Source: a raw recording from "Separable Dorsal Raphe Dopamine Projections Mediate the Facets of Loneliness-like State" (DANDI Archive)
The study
The authors image central amygdala neurons in freely moving DAT-Cre mice whose dorsal raphe dopamine neurons express the red-light-gated channel ChrimsonR or, as a control, tdTomato. They ask how this dopamine input and social isolation affect the way amygdala neurons represent social and non-social stimuli.

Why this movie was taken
It is one of many sessions, recorded group-housed with or without red light on the dopamine axons in the amygdala, or after 24 h of isolation. This is a group-housed, light-stimulation session of male C399 (ChrimsonR, intermediate rank). A 5 min three-chamber exploration precedes 10 min with a juvenile mouse and an object under cups; this excerpt starts 8.2 min into the recording, by protocol in the second phase. Neurons express GCaMP7f (brighter when active), seen by one-photon miniature microscope through a GRIN lens. Left: spatially filtered fluorescence. Right: change from each pixel's 25th percentile in this clip. Any outer ring is the lens rim, which can flicker with motion; dark halos round active cells come from the filter. The clip lasts 59.7 s (200 frames, about 0.3 s apart, each averaging 6 raw frames), already band-pass filtered and motion-corrected by the authors. Fast events are blurred; scale, behaviour and light-pulse times are not given. The clip was not chosen for its content and may be uneventful.

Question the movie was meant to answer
Which amygdala neurons change activity, when and where in the field, during a social test session with dopamine-axon stimulation?

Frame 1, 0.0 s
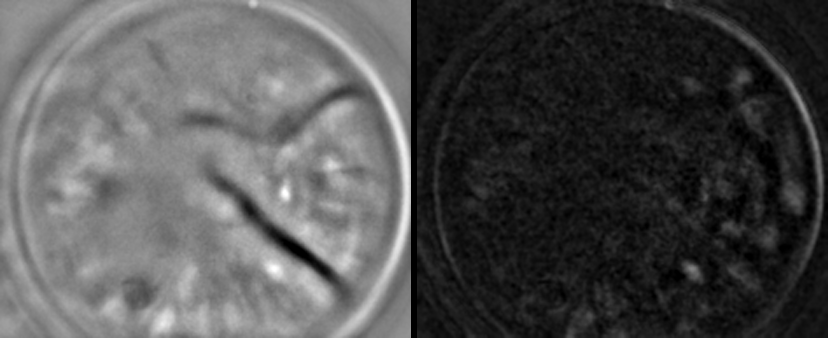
The central amygdala is a mostly GABAergic nucleus whose neurons inhibit one another and project to brainstem, hypothalamus and extended amygdala, helping to shape defensive, appetitive and social behaviour. Dorsal raphe dopamine axons reach it; in other work these axons also release glutamate, so red light on ChrimsonR could excite some cells quickly while dopamine receptors adjust others more slowly, and local inhibition could silence still others. GCaMP7f follows the calcium that enters as neurons spike. The session asks which cells change while this male can explore a juvenile or an object.

At this moment the network is only modestly active. A scattered minority of neurons sit above their own low baseline: a few soft spots near the lens edge, a fainter cluster beside the large vessel, and one compact, brighter cell across that vessel. Most of the remaining field, including the centre, is near baseline. Blood vessels cross the tissue as dark branches because haemoglobin absorbs light, and they hide cells beneath them. Bright patches in the filtered image need not be firing, since they may reflect indicator level or resting calcium. The broad glow near the rim could be out-of-focus cells or slight motion, and light delivery cannot be read from this frame.

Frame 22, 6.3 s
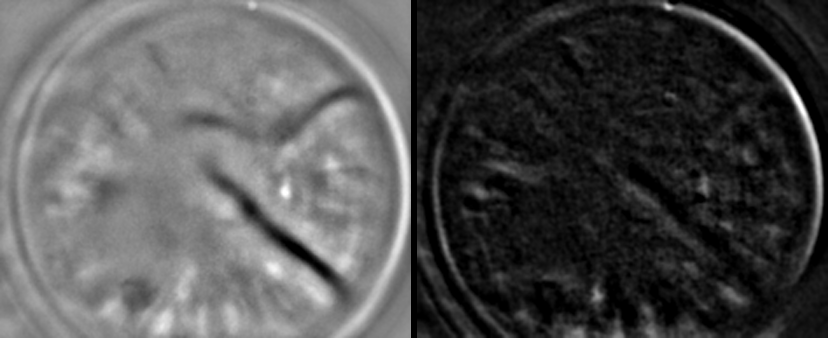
Activity is turning over among a few small groups of neurons rather than rising across the whole nucleus. The cells near the lens edge and the bright cell across the large vessel lose roughly 40–50% of their signal by 4.2 s, but they do not go silent. This slow, partial fade favours calcium falling as firing eases over motion as the source of that earlier signal. As they quiet, neurons at the lower margin brighten by 4.2 s, their shapes probably stretched by the lens. The clearest recruitment is a cell on the same side of the vessel as the bright one and farther along it, which climbs from near baseline at about 3 s to a strong signal by 5.4 s.

One spot near the lens edge stays below its baseline throughout, so it is probably a cell whose firing is low for now. Mutual inhibition, changing input or behaviour could explain this turnover; without pulse times, dopamine-axon drive cannot be assigned.

At 6.3 s the tissue has probably shifted, since the vessel gains paired light and dark edges and the rim flares, so the new streaks in the opposite cluster should not be read as firing.

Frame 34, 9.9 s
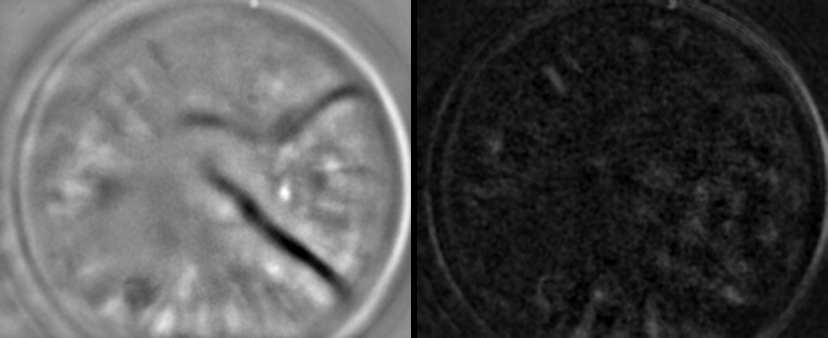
Most of the visible change comes from the brain moving or changing focus beneath the lens, but two neurons across the diagonal vessel can be followed through it. From 6.9 to 8.7 s both large vessels fall below their baseline while the tissue beside them brightens and the rim flares; all of this is nearly gone at 9.9 s. Neurons would not darken vessels, so the brightening across the cluster beside them should not be counted as recruitment. Vessel dilation could add to the darkening, but the flaring rim and the paired light and dark edges on a compact cell between the two vessels favour displacement.

The cell that rose by 5.4 s peaks near 7.2 s and keeps about 60% of that signal once the field settles, so its calcium rise was real. Its neighbour, the bright cell seen at 0 s, loses about two thirds of its signal between 7.2 and 9.9 s, consistent with its firing ending. A few lower-margin neurons stay slightly above baseline, and the dark spot near the lens edge returns to baseline. A faint streak by the small vessel and a spot in the opposite cluster are new at 9.9 s and are too weak to judge.

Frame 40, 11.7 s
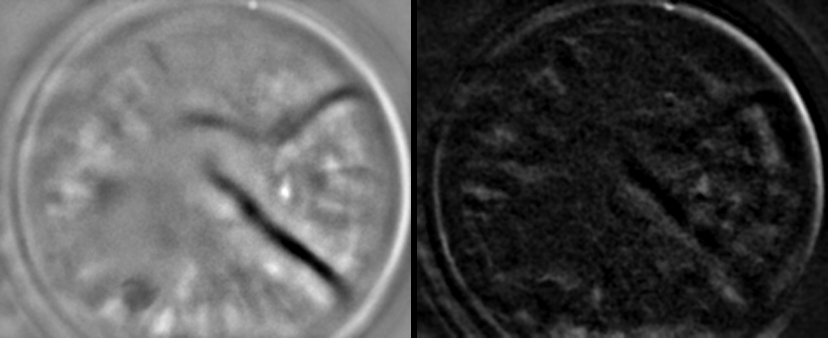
At least one quiet neuron, and probably two, start to gain calcium while the brain shifts beneath the lens again. The tissue jolts at 10.2 s, partly settles by 10.8 s, then drifts through 11.7 s as the rim flares. The diagonal vessel first gains a bright edge and then falls below baseline, repeating the earlier displacement, although a change in blood volume could add to the darkening.

A band grows beneath the upper vessel, near the lens edge. Its upper end stops sharply at the darkened vessel and is probably displaced tissue. Its lower end lies where the spot below baseline was at 0–6 s, and it climbs steadily from baseline at 9.9 s, even through the calmer 10.8 s frame, to one of the stronger signals by 11.7 s. Motion that comes and goes would not build so smoothly, so this cell has probably begun to fire. The spot in the opposite cluster also strengthens a little, although its shape changes with the shifts.

The compact cell stays slightly above baseline at 10.8 s, but its small, one-sided signal could be a shifted edge. The streak by the small vessel weakens, and most lower-margin neurons dim, consistent with falling calcium.

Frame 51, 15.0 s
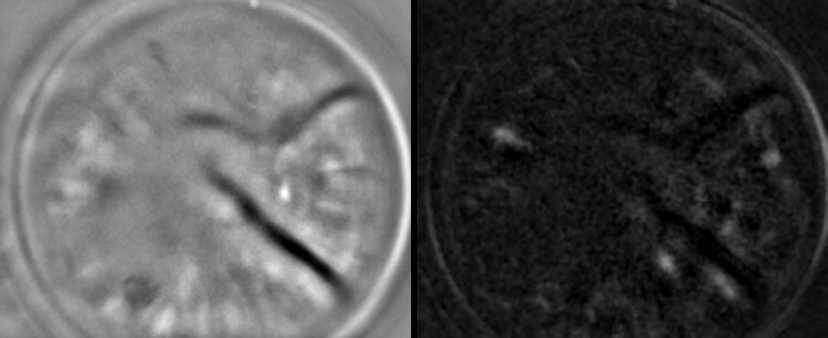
A small, scattered set of neurons becomes active in a staggered sequence, the clearest recruitment so far. The cell near the lens edge reaches a round, strong signal by 12.3 s and holds it. The opposite-cluster cell builds gradually over the whole interval. A cell on the lower-margin side of the diagonal vessel then rises steeply, more than doubling between 13.8 and 15.0 s. The rim flare drops from 13.8 to 14.4 s as these signals grow, which fits rising calcium from spiking. Onsets spread over about 3 s fit separate inputs or a slowly changing shared one better than a single pulse that excites every cell at once, but chance remains possible.

The newly active cell across the vessel is a neighbour of the bright one seen at 0 s, which has meanwhile fallen to or below its baseline. The compact cell weakens by 14.4 s, so its earlier signal was either ending activity or a shifted edge.

At 15.0 s both vessels darken again, suggesting a small shift or more blood volume. A second spot that appears along the diagonal vessel, close to the cell recruited at 5.4 s, is therefore less certain.

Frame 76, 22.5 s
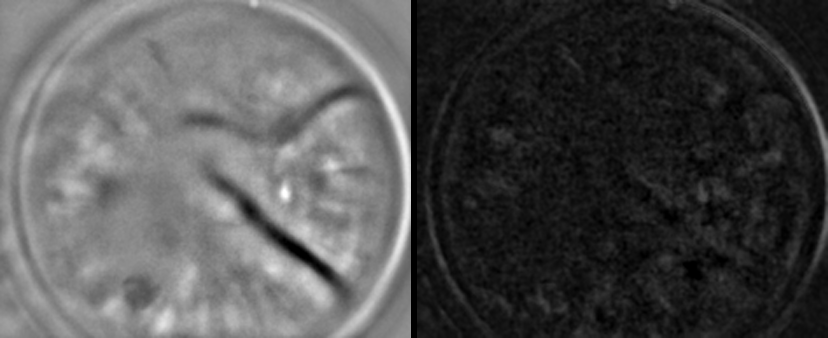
The small ensemble recruited by 15.0 s is winding down, and the field ends nearly quiet. The lower-margin-side cell beside the diagonal vessel halves in about 3 s. The opposite-cluster cell and the round spot near the lens edge decline more slowly and keep roughly half their peak at 22.5 s. In cerebellar boutons, jGCaMP7f fluorescence halves in about 0.13 s after ten spikes [PMC12045362]. Cell bodies clear calcium more slowly, but these long tails still probably reflect tapering firing, with inhibition or waning input as possible causes.

Activity overlaps in other cells. A spot between the compact cell and the diagonal vessel is present from 15.0 s, holds to about 17.4 s, then fades; a soft spot near the compact cell is clearer at 17.4–18.6 s and lingers. A weak neighbour in the opposite cluster comes and goes.

Two other sites sit below baseline. The darker one is the bright cell seen at 0 s, beside the fading lower cell; it stays dark after its neighbour fades, so a halo explains it poorly and low firing is likely. The other lies between the compact cell and its active neighbour, where part of the darkening could be a halo.

The second vessel-side spot becomes a streak, weakening its case as a neuron. The diagonal vessel's brightening at 21.3 s suggests displacement or reduced blood volume.

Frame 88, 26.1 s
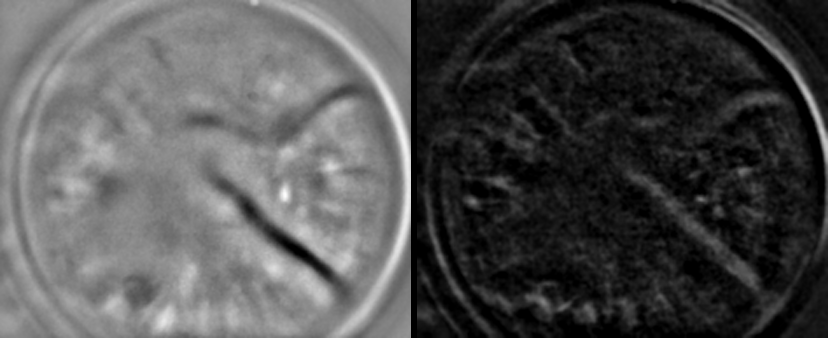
A sustained displacement of the brain relative to the lens dominates, but one neuron probably begins to fire within it. At 23.1 s the field is still nearly quiet, with faint, soft signals in the opposite cluster and beside the compact cell, consistent with the last low-level activity of the earlier ensemble. By 23.7 s the rim, both vessels, the lower margin and the opposite cluster all change within about 0.6 s, and they remain altered through 26.1 s.

Neurons cannot brighten a blood vessel, so the vessels' rise above baseline suggests displacement or defocus, perhaps with less blood absorbing light. Their change is opposite in sign to the earlier darkening, so the tissue probably moved a different way. The streaks in the opposite cluster and the narrow spots on the compact cell and nearer the lens edge appear with this jump, and are safer read as shifted cell edges.

A round spot beside the compact cell, on its diagonal-vessel side, behaves differently. It is absent at the jump and grows from about 25 s to 26.1 s, where a dark site lay at 15–22 s, so rising calcium is likely. The bright cell seen at 0 s stays below baseline across the vessel throughout, despite the shift, so it is still nearly silent.

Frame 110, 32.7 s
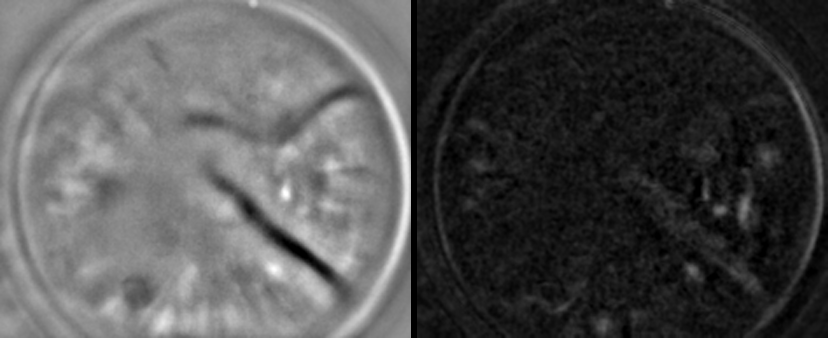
A small group of neurons on both sides of the diagonal vessel becomes active together, and it outlasts the tissue displacement that had obscured the field. The displacement is greatest near 27.5 s, persists through about 31.5 s, then largely resolves by 32.7 s. As it does, the opposite cluster's streaks and the upper vessel's brightening nearly vanish, supporting the view that those were shifted edges.

The round neuron beside the compact cell climbs more than twofold from 26.1 to 30.0 s, then loses about a third by 32.7 s. Across the vessel, a cell rises in step with it, from below baseline at 26.1 s to a clear peak near 30 s, and persists. It sits where the bright cell was at 0 s, so this is a second episode in that neuron. An elongated neighbour toward the lens edge rises over the same seconds and holds. All three keep rising as displacement eases, which favours calcium. A soft spot near the lens edge joins by 32.7 s at the site of the cell active from about 12 s, and one stands out at the lower margin.

Cells that rise together more readily suggest shared input, a behaviour or joint release from inhibition than inhibition of one another. Dopamine-axon drive still cannot be assigned.

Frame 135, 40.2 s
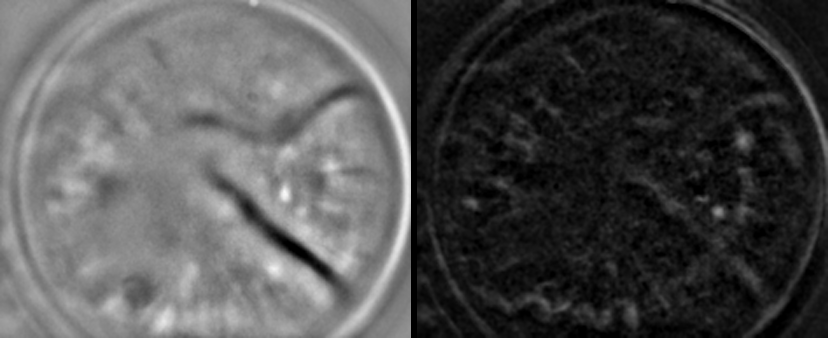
Activity outlasts its onset in several cells on the compact cell's side of the diagonal vessel, with peaks that overlap and then give way to a new neighbour. The round neuron beside the compact cell brightens again from 32.7 s to about 36.6 s, stays bright at 37.8 s when the tissue is calmest, then dims by 40.2 s. This supports the earlier calcium rise, and its duration suggests repeated spiking rather than one brief burst. Its elongated neighbour holds its level to about 36.6 s and then loses only about a quarter, so the two are active together. The soft spot near the lens edge roughly halves by 35.1 s. The cell across the diagonal vessel fades slowly, keeping about two thirds of its signal at 37.8 s.

A different neuron, closer to the upper vessel, appears at about 38 s and is clear by 40.2 s. Its compact, growing signal favours firing, although renewed displacement makes its size uncertain. It rises as the others decline, which could reflect changing input or mutual inhibition, neither tested here.

Streaks in the opposite cluster and wavy outlines at the lower margin strengthen at 33.9 and 40.2 s and weaken at 37.8 s, as the rim does, so they probably reflect displacement.

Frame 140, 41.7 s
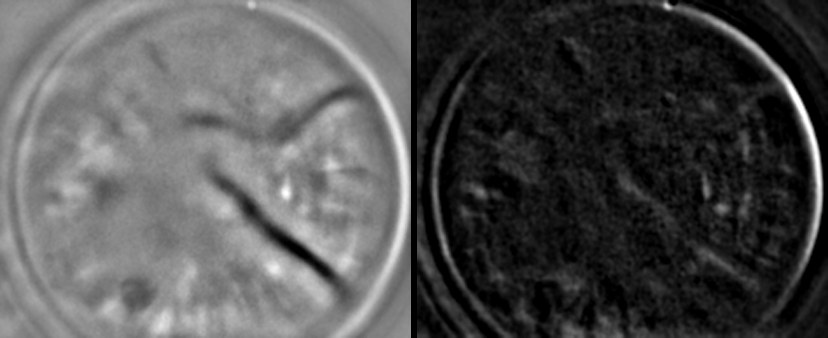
The neuron near the upper vessel stays active, and its neighbour is winding down. Its signal remains round and clear at 40.8 s, even as the lower-margin outlines and opposite-cluster streaks from 40.2 s fade. This strengthens the case for a real calcium rise. It has weakened only slightly by 41.4 s. The sharp drop and thin shape at 41.7 s coincide with a strong rim flare, so they are probably distortion by displacement and do not show that firing has stopped. The round neuron beside the compact cell dims more gradually and remains clearly above baseline, probably with tapering firing.

In the opposite cluster, a soft patch strengthens from 40.8 to 41.7 s as the sharper streaks there change. It lies at or beside the neuron recruited at 15.0 s, so weak renewed activity in that cell is likely, although it could be an out-of-focus neighbour. The compact cell's narrow, one-sided edge grows as the rim flares, so it is probably displacement rather than renewed firing. No broad recruitment is evident.

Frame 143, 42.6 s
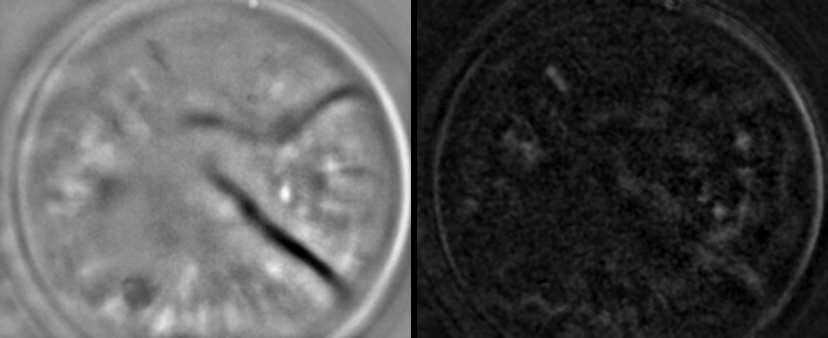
The tissue is settling back, and a few neurons stay active with no wider recruitment. The rim flare falls steadily from 41.7 to 42.6 s, and the compact cell's narrow edge shrinks with it, supporting displacement as its source. The neuron near the upper vessel instead changes from a thin streak to a compact, round spot and regains some signal, so low continued firing would fit better than a burst that had ended. The round neuron beside the compact cell also remains above baseline.

In the opposite cluster, the soft patch persists at or beside the site of the neuron active at 15.0 s while sharper spots nearer the rim fade, strengthening the case for weak activity there. A diffuse signal spreads from the elongated neighbour toward the diagonal vessel as motion eases, possibly from out-of-focus cells. A short, elongated signal beside the small vessel appears by 42.0 s and persists. It could be a newly active cell, but its shape and its place beside the vessel leave a shifted edge possible.

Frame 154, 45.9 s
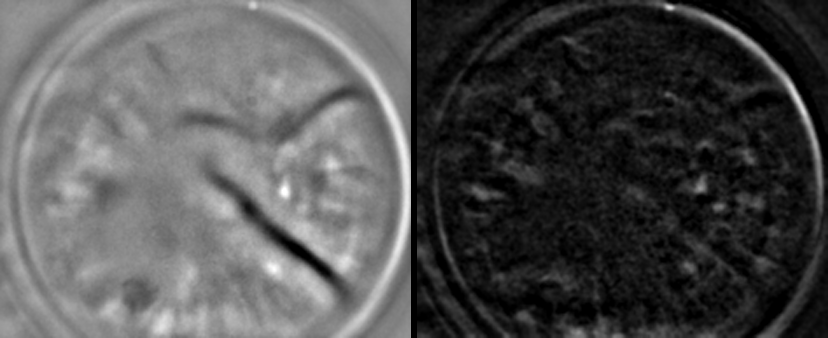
Activity passes from the neuron near the upper vessel to cells nearer and across the diagonal vessel. The upper-vessel neuron stays round and clear to 43.8 s, then is fainter at 44.7 s, when the rim and lower margin are calmest, so its calcium has probably fallen. The round neuron beside the compact cell remains above baseline throughout, consistent with sustained low firing.

The compact cell shows a soft signal in that calm frame and a stronger one by 45.3 s. Some renewed firing is plausible, but the later gain coincides with new displacement. A spot toward the lens edge is also visible from 44.7 s.

Across the diagonal vessel, the cell that was bright at 0 s and near 30 s is close to baseline at 44.7 s and then climbs smoothly to a clear spot at 45.9 s. The rim flares over the same second, so motion may add to it, but its round shape and familiar position make a third activity episode likely. In the opposite cluster, the soft patch is diffuse by 44.7 s; the sharp streaks there at 45.9 s appear with the rim flare and are insecure as firing. The signal beside the small vessel breaks into parallel stripes and fades, so it was probably a shifted edge rather than a new cell.

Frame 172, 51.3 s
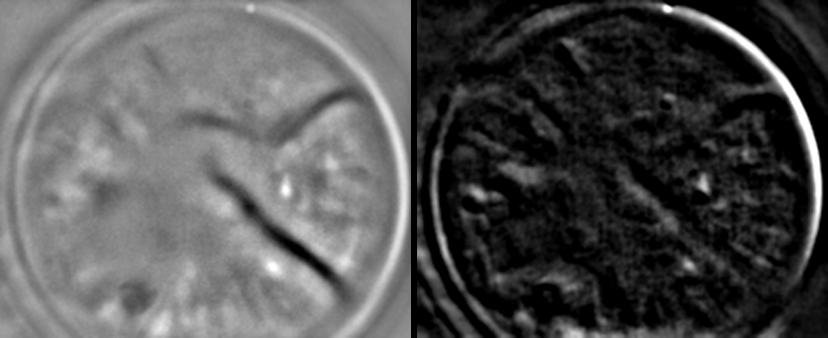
One neuron goes through a strong activity episode while the rest of the network stays quiet or winds down. The cell across the diagonal vessel, toward the lower margin, nearly doubles its signal from 45.9 to 48.6 s, and stands out most at that time, just when the rim flare and most tissue edges are weakest. It is then only slightly lower through 51.3 s, even as displacement grows. Calcium from sustained spiking explains this better than motion. The cell occupies the same place as the one that was bright at 0 s and again near 30 s, whereas the neuron that fired at 15.0 s lies farther from the vessel and stays quiet. Three episodes suggest a recurring input or repeated release from inhibition, though neither is tested here.

The round neuron beside the compact cell dims to a faint remnant by about 50 s, so its long, declining episode is nearly over. The compact cell keeps a weak signal at 48.6 s, but its paired light and dark edges mean much of its apparent gain is displacement.

The opposite cluster's streaks and the band along the diagonal vessel at 51.3 s accompany a strong shift, so they are not secure recruitment.

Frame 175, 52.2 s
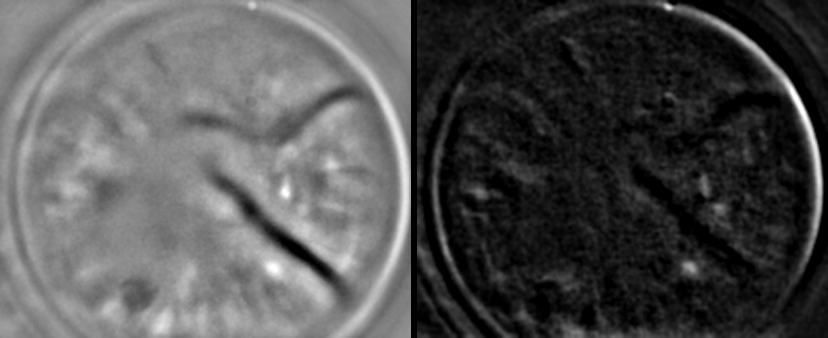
The round neuron beside the compact cell begins a new rise as the tissue settles, while most of the apparent activity at 51.3 s disappears. Its signal more than doubles between 51.3 and 52.2 s and stays compact on the compact cell's diagonal-vessel side as its surroundings dim. Motion would have faded with the flare, so renewed spiking is likely. The cell across the diagonal vessel is rounder and slightly stronger by 52.2 s as the rim flare falls, so its calcium also remains high, and the two are active together.

The compact cell instead loses signal together with its dark edge, supporting the view that much of its gain was displacement; only a weak, narrow remnant is left. The opposite cluster's streaks and the band along the diagonal vessel fade too, so neither represented wider recruitment. Both large vessels remain below baseline, so some displacement, or a little more blood, persists.

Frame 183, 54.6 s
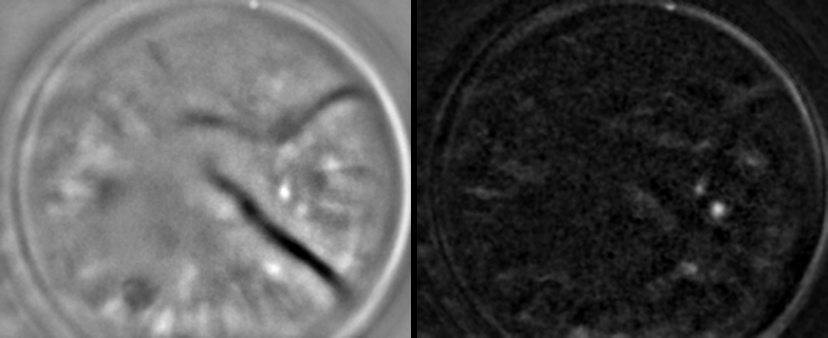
The round neuron beside the compact cell, on its diagonal-vessel side, becomes the strongest signal in the field. Its calcium, already rising by 52.2 s, gains about two thirds more from there to 54.6 s and stands out most when the rim flare is weakest and both vessels have returned near baseline. Motion would have faded with the flare, so repeated spiking building up calcium fits better. By 54.6 s it matches its level near 36 s, so this cell can be strongly re-engaged within about 20 s.

The cell across the diagonal vessel meanwhile dims by about 30% but stays active. Inhibition between the two could produce this opposite change, but they rose together at 26–30 s, and separate inputs would fit as well. A soft spot toward the lens edge appears by 53.1 s and remains at 54.6 s, probably a weakly active or out-of-focus cell.

The compact cell's wedge and dark edge shrink with the displacement, leaving a small signal consistent with low firing. The opposite cluster's streaks largely fade, arguing against wider recruitment.

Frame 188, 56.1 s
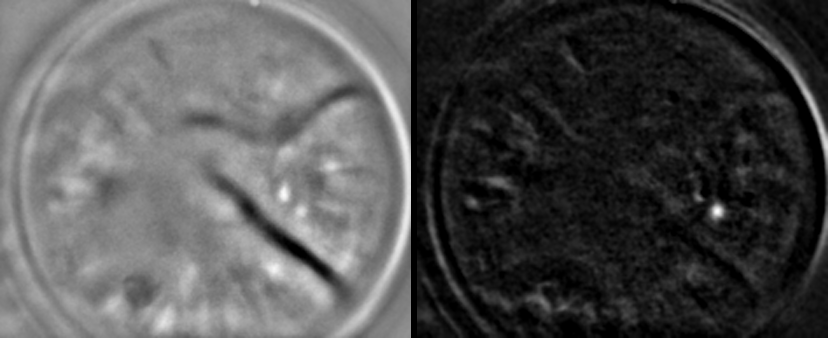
The round neuron beside the compact cell keeps raising its calcium and then pauses at a high level. It gains about a quarter from 54.6 to 55.5 s, when the rim is faint, and holds that level at 56.1 s as the tissue jolts, remaining compact and round. GCaMP7f would probably have dimmed by now after a single burst, so continued spiking is more likely.

The cell across the diagonal vessel is nearly unchanged to 55.5 s. Its drop at 56.1 s comes with the jolt and leaves a faint signal, so it cannot be read as the end of its firing. The soft spot toward the lens edge is only slightly weaker at 55.5 s and also drops mainly with the shift, so its activity cannot be judged either. The compact cell's small signal thins to a curved edge from 55.8 s, and any low firing there is lost.

At 56.1 s the opposite cluster's streaks, the lower-margin outlines and the small-vessel line return with the rim flare, so they indicate displacement, not recruitment. Activity remains limited to individual cells, and its link to dopamine-axon stimulation is still unknown.

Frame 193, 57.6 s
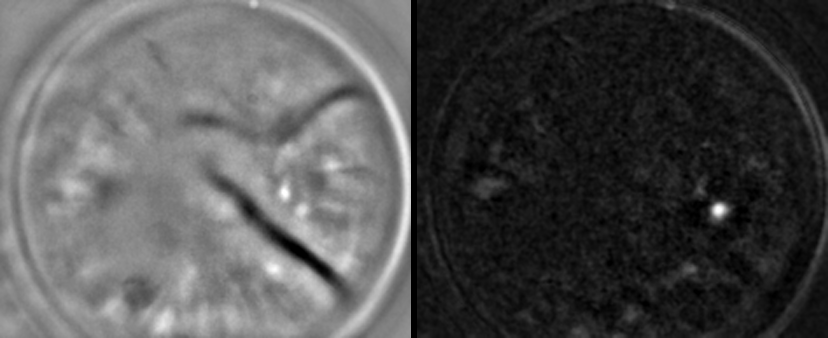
The round neuron beside the compact cell resumes its climb, now about 6 s after its rise began. Its signal gains roughly a fifth from 56.1 to 57.6 s and stays round while the displacement around it resolves, so the calcium is still building. A rise this long fits repeated spiking that adds calcium faster than the cell clears it, through persistent input or reduced inhibition.

From 56.4 to 57.3 s the rim flare, lower-margin outlines and small-vessel line fade together, supporting displacement as their source. The opposite cluster's sharp streaks collapse too, but a soft patch there grows as they do and is clear at 57.6 s, when the tissue is calm. That favours weak activity, perhaps in an out-of-focus cell. Across the diagonal vessel, a faint, elongated signal persists in the calmer frames, so that neuron still holds residual calcium or fires weakly. The compact cell keeps only a faint, uncertain trace, and no broad recruitment follows.

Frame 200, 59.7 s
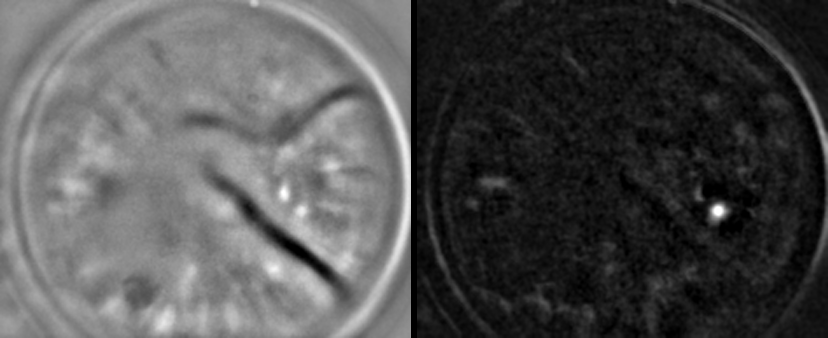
The round neuron beside the compact cell reaches its highest calcium of the clip and holds it to the end, about 8 s after its rise began. Its signal is level around 58.2 s, gains about a tenth by 59.1 s, and stays round after the tissue shifts from 58.8 s. Sustained spiking, kept up by persistent input or reduced inhibition, is the likeliest cause. Its lasting rise without an equal one in its neighbours argues against uniform excitation of the nucleus, but cannot show whether dopamine axons contribute.

The faint signal across the diagonal vessel dims by 58.2 s, consistent with residual calcium clearing, and is hard to follow once the shift begins. In the opposite cluster, the soft patch holds its strength through the calm 58.2 s frame, supporting weak activity there, then sharpens into a streak as the tissue moves.

Soft spots appear on both sides of the upper vessel from about 59.1 s, while the rim and lower-margin outlines are altered. They could be weakly active, out-of-focus cells, but displacement is at least as likely, and the clip ends before that can be settled.

